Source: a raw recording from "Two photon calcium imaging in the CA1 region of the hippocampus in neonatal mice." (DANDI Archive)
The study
The authors image hippocampal CA1 by two-photon microscopy in awake, head-fixed mouse pups aged 5 to 12 days, usually recording spontaneous movements too. They ask how pyramidal cell and inhibitory interneuron activity relates to the pup's own movements, and whether that changes with age.

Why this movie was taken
It is one of many recordings of spontaneous activity, not chosen for what it shows, and may be uneventful. The pup is a postnatal day 8 GAD-Cre mouse (191212_191220), imaged in the CA1 pyramidal cell layer. Virally expressed GCaMP6s (grey, brighter when calcium rises) is in both pyramidal cells and interneurons; the tdTomato channel identifying interneurons is not shown, so the types cannot be told apart by label. One panel, 168 frames, 0 to 59.36 s, about 0.36 s apart, each averaging 3 raw frames (about 8.4 Hz). Pixels are nominally 1 µm after 2x enlargement. No stimulus was given. Recorded movements: startle at 42.8 s; twitches at 7.9, 12.8, 14.0, 19.7, 23.0-24.3, 30.9, 54.0 and 58.1-59.2 s. Motion-corrected by the authors, edges trimmed, lightly smoothed, fixed contrast; no bleaching correction stated. Body movements can shift the focal plane, and averaging blurs fast changes.

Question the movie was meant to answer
Which cells change in brightness during spontaneous activity, when and where, and does this bear any relation in time to the recorded movements?

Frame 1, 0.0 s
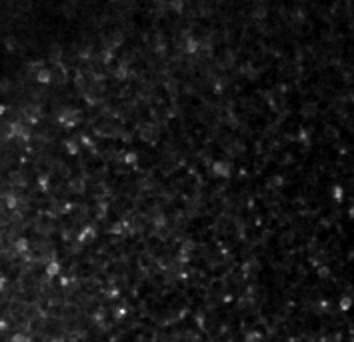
The CA1 pyramidal layer of this eight-day-old pup is a tightly packed sheet of excitatory neurons, with GABAergic interneurons scattered in and around it. When a neuron fires, calcium enters through voltage-gated channels and GCaMP6s brightens, rising over a fraction of a second and fading over a second or more, so each transient reports a recent burst better than single spikes. In other work on neonatal rodents, twitches and startles send sensory feedback through thalamus and cortex to the hippocampus, where they trigger brief synchronous activity; as perisomatic inhibition matures towards the second week, that response weakens or reverses. This pup sits near that transition, and the recording asks which cells fire around its movements.

At the start, with the first recorded twitch still almost eight seconds away, most of the layer looks quiet: many somata are barely distinguishable from the dim mesh of processes and neighbouring cells. A scattered minority stand out, some as rings with darker centres, as expected when GCaMP stays out of the nucleus, others as compact spots that could be small somata, dendrites cut in cross-section or debris from unhealthy cells. One frame cannot separate ongoing firing from strong indicator expression, and brightness does not identify interneurons.

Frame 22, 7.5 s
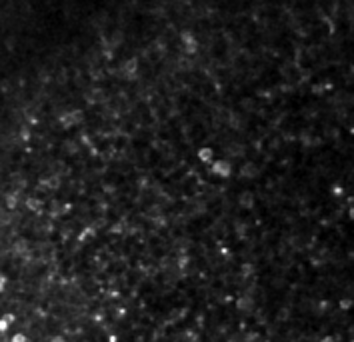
The layer lets its calcium fall, then fires a broad burst well before any recorded movement. From 0 to 3.6 s, several somata bright at the start fade into the surrounding mesh, so they were probably in the tail of earlier transients. Fixed structures stay in place and brightness later returns, which argues against drift or bleaching.

A soma at the field's edge is already intensely bright by 3.6 s. From 4.3 s cells and the mesh between them brighten in every part of the field, reaching a peak at 5.7-6.0 s. Near the centre, a large soma recovers by 5.0 s; its ring-shaped neighbour starts at 5.7 s, peaks at 6.0-6.4 s and is dimmer at 7.5 s. Activity dips at 6.4-6.8 s and climbs again to 7.5 s. The shared rise suggests a common drive, probably recurrent or entorhinal, while the cell-by-cell stagger over 1-2 s argues against one synchronous discharge. The burst peaks about 2 s before the first recorded twitch at 7.9 s, so that twitch cannot have evoked it, though undetected movements remain possible.

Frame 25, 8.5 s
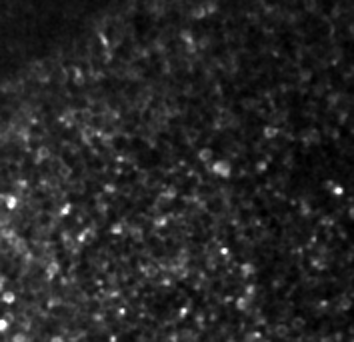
The layer recruits neurons widely just after the first recorded twitch at 7.9 s. Activity was already creeping up from 6.8 s and a few somata are brighter at 7.8 s, but the climb becomes about three times steeper after the twitch and peaks 0.6-1.0 s after it. By 8.5 s many somata and the mesh have brightened, most strongly in the lower left, nearest the intensely bright edge cell, but also in distant parts of the layer. Roughly a third of the field now stands above its quiet level, against a tenth at 7.8 s. Individual bright somata are still a minority, so a shared input has probably raised calcium in many cells and processes while only some fired strong bursts.

The delay fits sensory feedback: in neonatal rats, somatosensory stimulation evokes hippocampal early sharp waves after about 0.2 s (PMC10217913), and the slow GCaMP6s rise adds to that. However, activity was already rising, so one twitch cannot exclude coincidence. Some thin processes and ring outlines also appear or vanish at 8.5 s, so a small focal shift may contribute, although several landmark cells hold position. Meanwhile the central ring-shaped neuron keeps fading as its earlier transient decays, while its large neighbour brightens further.

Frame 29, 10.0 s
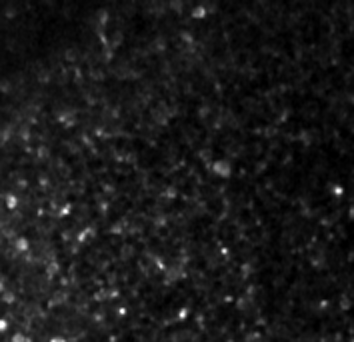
The layer comes off its activity peak as most recruited neurons clear their calcium, while a few join late. Several somata that brightened around the twitch fade stepwise from 8.9 to 10.0 s and the mesh between them dims too, as expected when firing stops, calcium is pumped out and GCaMP6s slowly releases it. The central ring-shaped neuron has nearly merged into the background, and its neighbour is now fading as well.

Against this decline, one soma close to the bright edge cell emerges at 9.2 s and is clearly bright by 9.6 s, over 1.5 s after the twitch. It was probably driven by ongoing local activity rather than directly by feedback from the movement.

Rings, thin processes and a beaded, axon-like string appear together at 8.9 s. Some persist, but the string is gone by 9.6 s. A focal shift could explain this abrupt swap, so the recruitment I described at 8.5 s may be partly overstated.

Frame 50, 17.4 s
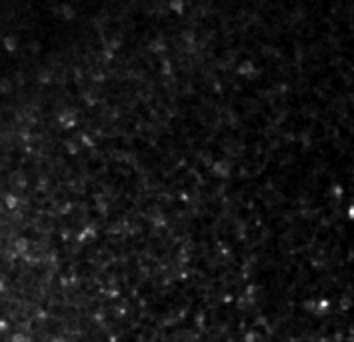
The layer first quiets, then recruits a new set of neurons after the twitch at 12.8 s, but not after the one at 14.0 s. Up to 12.1 s most cells and the mesh keep dimming, apart from isolated transients such as a compact spot that is bright at 11.4 s and roughly half as bright a second later. Activity then climbs to a peak at 13.9 s, 1.1 s after the first twitch, as several ring-shaped somata and the mesh brighten. From the twitch at 14.0 s onward it falls, and most rings are dimmer or lost by 14.9 s.

The rise at a delay like that after 7.9 s strengthens the case for twitch feedback. The missing response at 14.0 s suggests a brief refractory state or chance. The plane also moves: at 13.2 s the upper field blurs into slanting, probably dendritic streaks and sharpens again by 13.5 s, so the first twitch briefly displaced the tissue, and a landmark process stays altered until 16.4 s. Two cells outlast the rest: one bright from 14.2 s and an edge soma that strengthens to 16.4-17 s, over 2 s after the last twitch. Repeated local firing probably sustains them.

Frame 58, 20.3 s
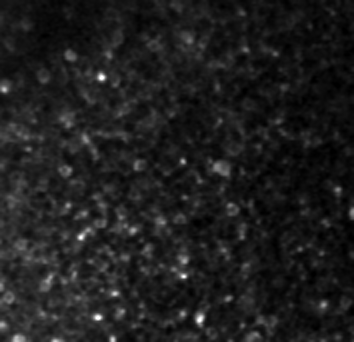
The layer starts a broad recruitment well over a second before the recorded twitch at 19.7 s, so that twitch cannot have triggered its start. The mesh begins to brighten at 18.1-18.5 s, several ring-shaped somata stand out at 18.8 s and more by 19.2 s, in distant parts of the field. Recurrent or entorhinal bursting could have started this. An undetected movement is a serious alternative, because the large central soma breaks into a vertical smear at 18.1-18.8 s and recovers by 19.5 s, as if the plane had shifted just as the rise began. A shared drive to movement and CA1 is also possible.

The first climb levels off at 19.2-19.9 s, when some early cells are already dimming while a compact cell and an edge soma have become bright. By 20.3 s, 0.6 s after the twitch, activity climbs again: the central soma and the mesh are brighter still, so twitch feedback could have added a second phase. A branched landmark keeps its position, so a focal shift is unlikely to explain most of the change.

This early onset weakens my earlier case for twitch feedback as the main trigger.

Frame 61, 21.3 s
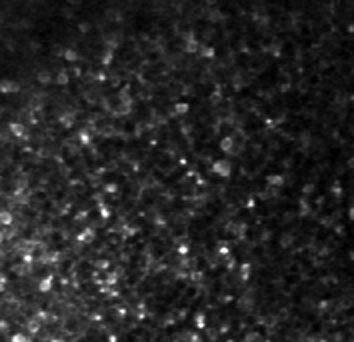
The layer now makes its main climb, 0.9-1.6 s after the twitch at 19.7 s, as recruitment spreads to many new cells faster than earlier ones clear calcium. The fraction of the field above its quiet level more than doubles between 20.3 and 21.3 s. A teardrop-shaped soma with a short process, dim at 20.3 s, brightens sharply within the same outline by 20.6 s and stays bright. That is a convincing calcium rise, probably from a burst that also invaded its proximal dendrite. A ring-shaped edge soma and several compact spots follow by 21.0 s, and more somata and the mesh across the field by 21.3 s, as several rings bright at 20.3 s fade.

This second, larger rise after the plateau around the twitch fits feedback boosting a burst already under way. It also outlasts a single brief volley, so sustained network bursting probably carries it, and bursting alone could look the same.

The branched landmark I used to argue against a focal shift shrinks to a bright spot by 21.3 s while other rings swap, so part of the latest turnover may be focal, although a large central soma keeps its shape.

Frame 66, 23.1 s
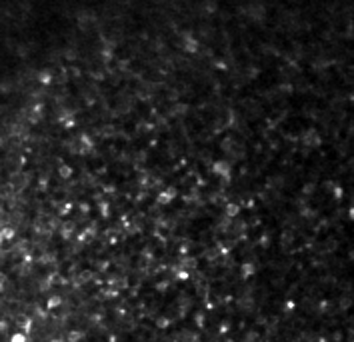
The layer reaches the peak of this burst at about 22.0 s, some 2.3 s after the 19.7 s twitch, and then starts down while still recruiting new neurons. A third of the field stands above its quiet level at the peak. A ring-shaped soma near the large central cell brightens by 21.7 s and a smaller ring by 22.0 s, and both stay visible. A soma at the lower left emerges faintly at 22.0 s and strengthens to 23.1 s, and a compact spot appears abruptly at 22.7 s. The teardrop soma fades between 21.7 and 22.4 s as it clears calcium, and the mesh is dimmer by 23.1 s.

All these cells started before the next twitches, recorded from 23.0 s, so those cannot have evoked them. Successive local bursts, probably sustained by recurrent or entorhinal input, fit best; the lead before movement could also reflect a shared drive or coincidence.

Some turnover is probably focal: the teardrop's process outlasts its body, the branched landmark regains its branches, and the large central soma gains a tail by 23.1 s.

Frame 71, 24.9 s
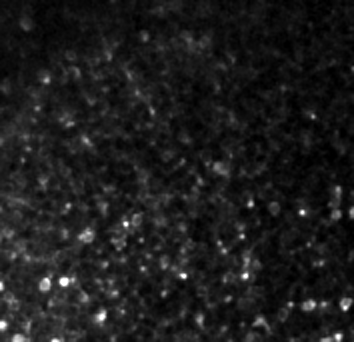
The layer swaps one active group for another during the twitch series at 23.0-24.3 s, with a small rebound on top of a declining burst. Ring-shaped neurons that were bright at 23.1 s, including the one near the large central soma, fade by 23.8 s. The field as a whole brightens slightly at 23.8-24.2 s, most clearly at the lower right, before falling steeply to 24.9 s. There, a ring-shaped soma appears by 23.5 s and strengthens, and a row of cells joins it. At 23.8 s a compact soma and a second cell below it light up on the left, and a neighbouring ring rises stepwise from 24.2 s to 24.9 s within a stable outline. That ring is the most convincing calcium rise.

These onsets, about 0.5-1.5 s after the first twitch, and the rebound with them fit sensory feedback, but turnover had already begun, so continuing local bursts remain equally plausible. The compact soma's near-instant appearance, an arched process that comes and goes, and new thin processes also suggest a focal shift, probably movement-related, so the number of recruited neurons is uncertain.

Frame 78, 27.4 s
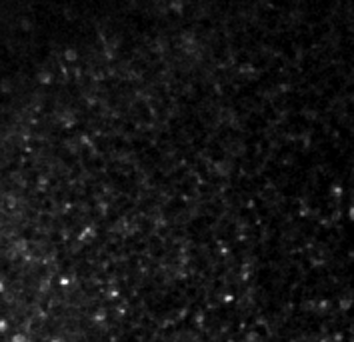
The layer falls quiet after the twitch series, as recruited neurons stop bursting together and clear their calcium. The ring-shaped soma beside the bright compact cell fades steadily from 24.9 s to a faint outline by 26.3 s, without moving or changing shape. That supports my reading of its rise as a real transient, and the 1-2 s decline fits GCaMP6s decay. Rings toward the centre, the row of cells at the lower right and the mesh dim over the same period, which suggests that the shared drive has lapsed. No twitches are recorded here, so the lull fits missing sensory feedback, but a spontaneous pause between bursts would look the same.

A few elements depart from this decline. A compact spot at the lower right, dim at 25.6 s, is intense by 26.3 s and still bright at 27.4 s, so isolated firing probably continues without recorded movement. A ring-shaped soma at the upper left emerges more gradually, by 27.0 s. The bright compact cell shrinks but persists, through repeated firing or strong baseline fluorescence.

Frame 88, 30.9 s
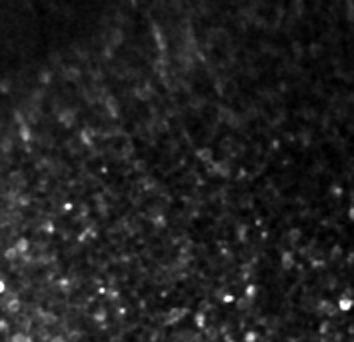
The layer breaks its lull with a broad recruitment that starts about 1.5 s before the twitch recorded at 30.9 s, so that twitch cannot have triggered it. The layer is mostly quiet until 29.1 s, apart from one soma near the left edge that lights up by 28.4 s. The mesh begins to brighten by 29.5 s, and by 29.9 s several ring-shaped somata stand out near the centre. At 30.2 s a ring-shaped soma near the lower right edge, faint at 29.9 s, becomes intensely bright in place, which is a convincing burst.

More somata brighten by 30.9 s while some early central rings fade, so recruitment again passes between groups. The lead resembles that at 19.7 s, favouring internally generated bursting, a drive shared with movement, or an undetected earlier movement over feedback from the recorded twitch.

Elongated, probably dendritic, processes appear in the upper field by 30.6 s and lengthen at 30.9 s, when the left-edge soma also changes shape. The tissue may therefore have begun to move slightly before the recorded twitch, and focal shift probably inflates the late count.

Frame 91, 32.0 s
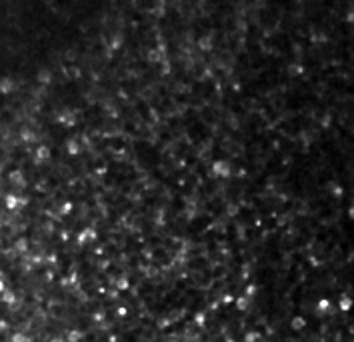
The layer carries its recruitment past the 30.9 s twitch to one of its strongest peaks, at 32.0 s, with new neurons joining as earlier ones clear calcium. On the left, a soma barely visible at 31.3 s becomes intensely bright by 31.6 s and stays so, while the pair of ring-shaped somata below it fades. At the lower right, a compact cell lights up beside the soma that burst at 30.2 s, which is now dimming in place as its transient decays. The large central soma brightens more gradually, and several rings emerge by 32.0 s.

The peak, 1.1 s after the twitch, fits sensory feedback by its timing. However, the layer climbs at about the same pace before and after the twitch, so continuation of the earlier burst explains the rise just as well.

The number recruited remains uncertain: the elongated upper processes break into beads and spots and the mesh sharpens across the field, so the focal plane is probably still shifting. The brighter mesh could also include real calcium entry into dendrites and axons. One arm of the hook-shaped landmark, already faint, also brightens by 32.0 s, probably through calcium rather than focus.

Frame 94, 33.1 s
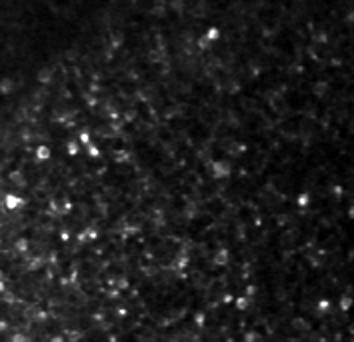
The layer narrows its activity to fewer, strongly active neurons while the shared activity subsides. By 32.3 s a ring-shaped soma on the left brightens sharply within an unchanged outline and stays bright, the most convincing new burst here. The compact soma beside it also brightens but is fading by 33.1 s, and the left-edge soma brightens further together with its short process, consistent with calcium entering the proximal dendrite.

At 32.7 s, 1.8 s after the twitch, two adjoining compact cells, another in the upper field and one on the right become intensely bright almost together and persist. That is late for direct twitch feedback; local bursting or shared recurrent or entorhinal input is more likely. Meanwhile the mesh and several other somata dim as calcium clears.

Some of this turnover is probably still focal: near the new pair, a crescent-shaped profile breaks up, and a soma below shrinks to a spot as thin processes beside it change shape.

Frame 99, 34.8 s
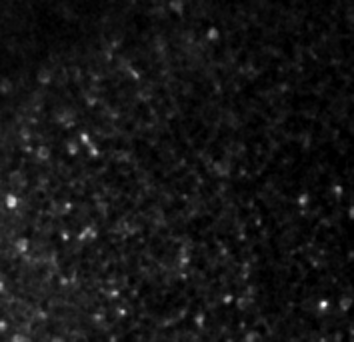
The layer falls quiet as the shared drive lapses and its neurons clear calcium together, 2-4 s after the 30.9 s twitch. The mesh and most somata dim steadily from 33.1 to 34.8 s. On the left, the ring-shaped soma that burst at 32.3 s fades stepwise within an unchanged outline, supporting a real transient with the slow decay of GCaMP6s. The left-edge soma stays bright while its short process fades almost completely by 34.8 s, perhaps because a thin dendrite, with more membrane for its volume, clears calcium faster.

The adjoining compact pair also fades in place, more slowly; a faint bridge between them leaves open that they belong to one cell. Since the branched landmark largely holds its shape, focal shift explains little of this decline.

One thin, probably dendritic process in the upper field goes against the trend, emerging by 34.1 s and persisting, through local calcium entry or slight focal drift. With no movement recorded, the lull resembles the one after 24.3 s, but a self-terminating burst would look the same.

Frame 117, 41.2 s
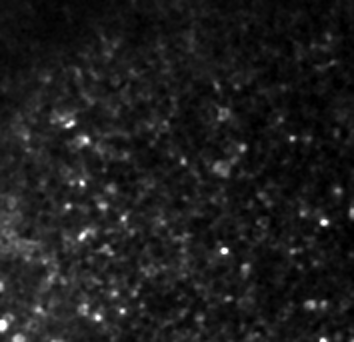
The layer resumes firing without any recorded movement, so neither the lull nor recruitment follows the twitches closely. On the left, a soma faint at 34.8 s is intense by 35.9 s and then fades in place over the next few seconds, a convincing transient. By 37.0 s ring-shaped somata and mesh brighten across the field. Different neurons then follow: an edge soma at the lower left is intense by 38.0 s, a compact cell right of centre lights up by 39.1 s and stays bright, and a soma at the upper left joins by 40.2 s. The large central soma brightens by 38.0 s and holds, probably through repeated firing.

This staggered sequence, more than 4 s after the last twitch and before the startle at 42.8 s, favours internally generated bursting, though unrecorded movements remain possible. The upper member of the adjoining pair becomes bright by 38.0 s while the lower is lost, making two cells likelier. Many rings come and go around 37.0 s, and the left-edge mesh blurs and brightens at 41.2 s, so focal shift may inflate the count.

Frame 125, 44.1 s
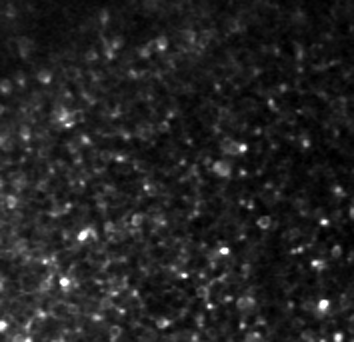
The layer recruits neurons widely after the startle at 42.8 s, although smaller groups were already active. Up to 42.3 s the mesh at the left edge and several nearby somata dim, while a ring-shaped soma in the upper middle and a pair of rounded profiles near the lower right emerge. Both are bright by 42.7 s and fading by 43.7 s, so the startle cannot have triggered their onset.

On the left, a soma with a curved process, fading since 41 s, brightens abruptly in place at 43.0 s, in the first frame after the startle, and stays bright. This is a convincing calcium rise with the timing expected of a startle-evoked response. The field as a whole then climbs steeply: by 43.7 s a lower-left soma is intense and a left-edge ring and several upper-left somata stand out, and more rings follow by the peak at 44.1 s. This delay of up to 1.3 s fits sensory feedback amplifying internally generated activity, but a drive shared with movement remains possible.

Fine processes and ring outlines sharpen field-wide at 43.7-44.1 s, so startle-related focal shift probably inflates the count, though the large central soma keeps its position.

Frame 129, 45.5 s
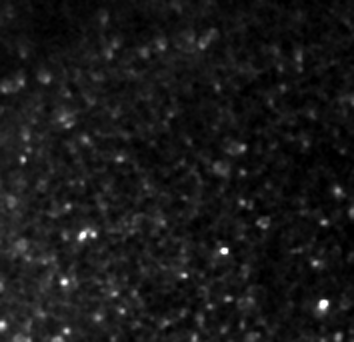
The layer comes down from its post-startle peak as most recruited neurons stop bursting and clear calcium together. From 44.1 to 45.5 s the mesh dims across the field and many ring-shaped somata fade. The intense lower-left soma dims slowly in place, supporting a real transient with slow GCaMP6s decay. The decline begins within about 1.5 s of the startle, so this single movement is followed by a brief response, not prolonged firing, although a self-terminating internal burst would look similar.

A few elements go the other way. On the left, the tip of the curved process becomes a distinct bright spot by 44.8 s while its soma stays bright: either local dendritic calcium entry or a small neighbouring cell firing. An upper-field soma stands out by 44.4 s, then fades, and a compact left-edge spot appears by 44.8 s and persists. These late onsets, 1.6-2 s after the startle, probably reflect local firing.

Some fine processes fade abruptly, so the focal plane may also be settling, but landmark cells hold position.

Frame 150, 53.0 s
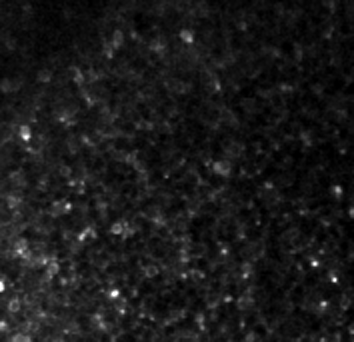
The layer finishes its post-startle decline, then restarts staggered, sparse firing with no recorded movement between the 42.8 s startle and the 54.0 s twitch. By 46.2 s most cells are dim. The left soma with the curved process fades slowly in place, while the tip fades faster and brightens again by 49.4 s as the soma keeps dimming. The two are therefore active independently, and the tip is probably a separate small cell or process.

A compact cell right of centre becomes intense by 48.0 s and fades over the next few seconds. A ring-shaped lower-left soma follows by 49.1 s and dims within the same outline to 53.0 s, a convincing burst with slow calcium clearance. By 51.9 s a left-edge soma and a compact lower-left cell are intense and the large central soma has brightened again; an upper-left soma joins by 53.0 s.

These successive onsets, over 5 s after the startle, favour local or recurrent bursting over direct feedback. Some turnover is probably focal: an upper-left ring at 50.5 s gives way to an elongated process by 51.9 s, and fine rings sharpen by 53.0 s.

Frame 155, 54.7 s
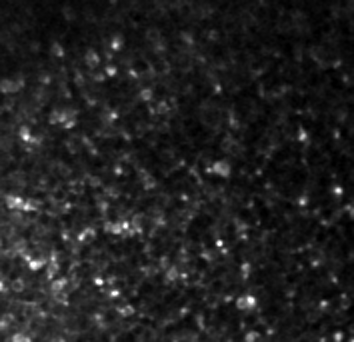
The layer builds a burst that starts about a second before the 54.0 s twitch and climbs further after it. More than half of the total rise comes before the twitch. Brightening begins at 53.0-53.3 s, when a group at the lower left and the surrounding mesh light up. By 53.7 s a compact cell at the lower right is intense beside a dimmer ring-shaped neighbour, and a pair of small rings at the lower left and a spot at the upper left have joined. The twitch cannot have triggered these.

By 54.4 s, 0.4 s after the twitch, a lower-left soma with a tapering process and a compact cell nearby become intense. By 54.7 s a left-edge group, several upper-left somata and a compact cell below the large central soma join, and the burst peaks. The recruitment steepens again at this point, which fits sensory feedback amplifying a burst already under way, as I proposed for the startle, though self-propagating activity or a drive shared with movement remains possible.

A hook-shaped process and the large central soma keep their places, so focal shift probably explains only part of the rise. Near the hook, however, one ring is replaced by others at 54.0 s, so local counts are uncertain.

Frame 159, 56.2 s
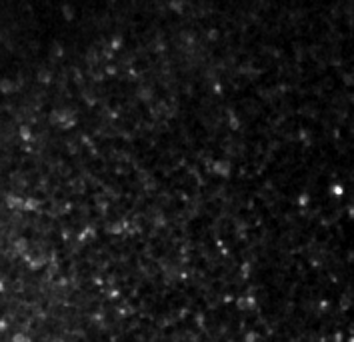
The layer ends its burst within about 1.5 s of the 54.0 s twitch, as most recruited neurons stop firing strongly and clear calcium together. The lower-left soma with the tapering process, the left-edge group, the two compact cells below and the surrounding mesh all dim stepwise from 55.1 to 56.2 s. They hold position and largely keep their outlines, so calcium clearance and slow GCaMP6s decay explain most of the decline, and the rises I described at 54.4-54.7 s were probably mostly real. As after the startle, a brief response to feedback and a self-terminating internal burst would look alike.

Two compact cells on the right go against the trend: both brighten by 55.1 s, and the one nearer the edge stays intense to 56.2 s, over 2 s after the twitch, probably through repeated firing. A spot beside the large central soma nearly vanishes between 55.1 and 55.5 s, abruptly enough that a small focal change may contribute there.

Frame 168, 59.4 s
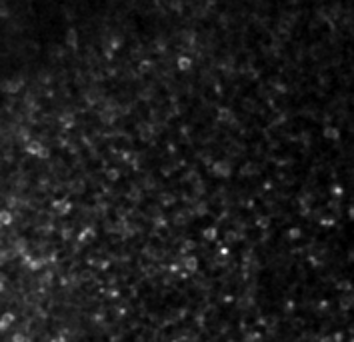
The layer falls to one of its quietest states, then recruits neurons widely during the twitch series at 58.1-59.2 s. From 56.2 to 58.3 s the mesh and most somata dim, while the intense cell near the right edge fades only slowly, as if still firing or clearing calcium. By 59.0 s, 0.9 s after the first twitch, ring-shaped somata and mesh have brightened across the field. The lower-left soma with the tapering process brightens again in place, a convincing burst. By 59.4 s a left-edge ring, an upper-field ring and a compact cell below the large central soma join.

Unlike at 19.7 or 30.9 s, no broad rise precedes these twitches, making this one of the better cases for sensory feedback. Coincidence with an internal burst remains possible. A few profiles stretch at 58.3 s and fine rings sharpen afterward, so movement and focal shift probably inflate the count, although the hook-shaped process holds its shape.

Over the minute, recruitment often clusters around movements, but its variable lead and its occurrence without them suggest that twitches probably modulate ongoing bursting rather than being its sole cause.

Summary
The neonatal CA1 pyramidal layer alternates lulls with bursts, in which the mesh brightens across the field while scattered neurons join in sequence. Firing admits calcium, which GCaMP6s reports as a fast rise and a decline over one to several seconds. A broad burst peaked at 5.7-6.0 s, about 2 s before any recorded movement. Recruitment then widened after the twitches at 7.9 and 12.8 s, but not after the one at 14.0 s. Bursts that began about 1.5 s before the twitches at 19.7 and 30.9 s continued past them to the strongest peaks, at 22.0 and 32.0 s. The layer quieted around 26-29 s and by 34.8 s, and resumed firing from 35.9 s without recorded movement. Recruitment steepened after the 42.8 s startle and 54.0 s twitch, although the second burst was already more than half grown, and each began to subside within 1.5 s. From a quiet state at 58.3 s, neurons lit up widely by 59.0 s. Recurrent or entorhinal drive probably generates much of this, with movement feedback perhaps amplifying it. Focal shifts make cell counts uncertain.

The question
The movie answers this partly. It clearly shows that scattered ring-shaped and compact cells change brightness, in different sets at 20.3, 30.9, 44.1 and 59.4 s. The most convincing rose or faded in place: the teardrop soma at 20.6 s, the lower-right soma at 30.2 s, the left ring at 32.3 s and the left soma that jumped in the first frame after the startle.

The layer's mean brightness rose clearly in the 0.7 s after seven of the nine movements or movement series, on average more than after randomly chosen times; the exceptions are 14.0 s and the series from 23.0 s. It peaked 0.6-1.3 s after most of them, but 2.3 s after the 19.7 s twitch. The earlier onsets at 18.1-18.5 and 29.1-29.5 s, and firing at 4.3-6 s, 35.9-41.2 s and 48.0-53.0 s without recorded movement, argue against recorded movement as the sole trigger. A focal shift at 18.1-18.8 s hints that some movements went unrecorded. One minute, few events and focal shifts leave causality unresolved. Cell types and age effects cannot be addressed.

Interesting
1. Successive bursts recruit largely different neurons: any two share at most about a quarter of the bright spots active in either. That is close to, or somewhat above, what independent draws would give, so it shows no sign that cells sit out after firing. I am moderately confident about the turnover, less about its cause because focal shifts add false members. Test: volumetric imaging with a structural marker, comparing cell overlap with shuffled data.

2. The large central soma brightens with nearly every burst, following the layer's mean activity more closely than almost any other bright spot (correlation about 0.86), and nearly merges with the mesh in lulls. It lacks a clear dark nucleus. It could be an interneuron or early-born cell receiving input from much of the layer, or an overexpressing, unhealthy one. I am confident of the correlation, though out-of-focus light may add to it, but not of its identity. Test: check tdTomato, examine nuclear GCaMP filling, and record from it electrically.

3. Bursts around 30.9, 42.8 and 54.0 s end in shared declines, suggesting self-termination by inhibition, synaptic depression or potassium currents. I am fairly confident of the declines, but not of the mechanism; loss of input would look similar. Test: record field potentials and intracellularly while silencing interneurons or entorhinal input.

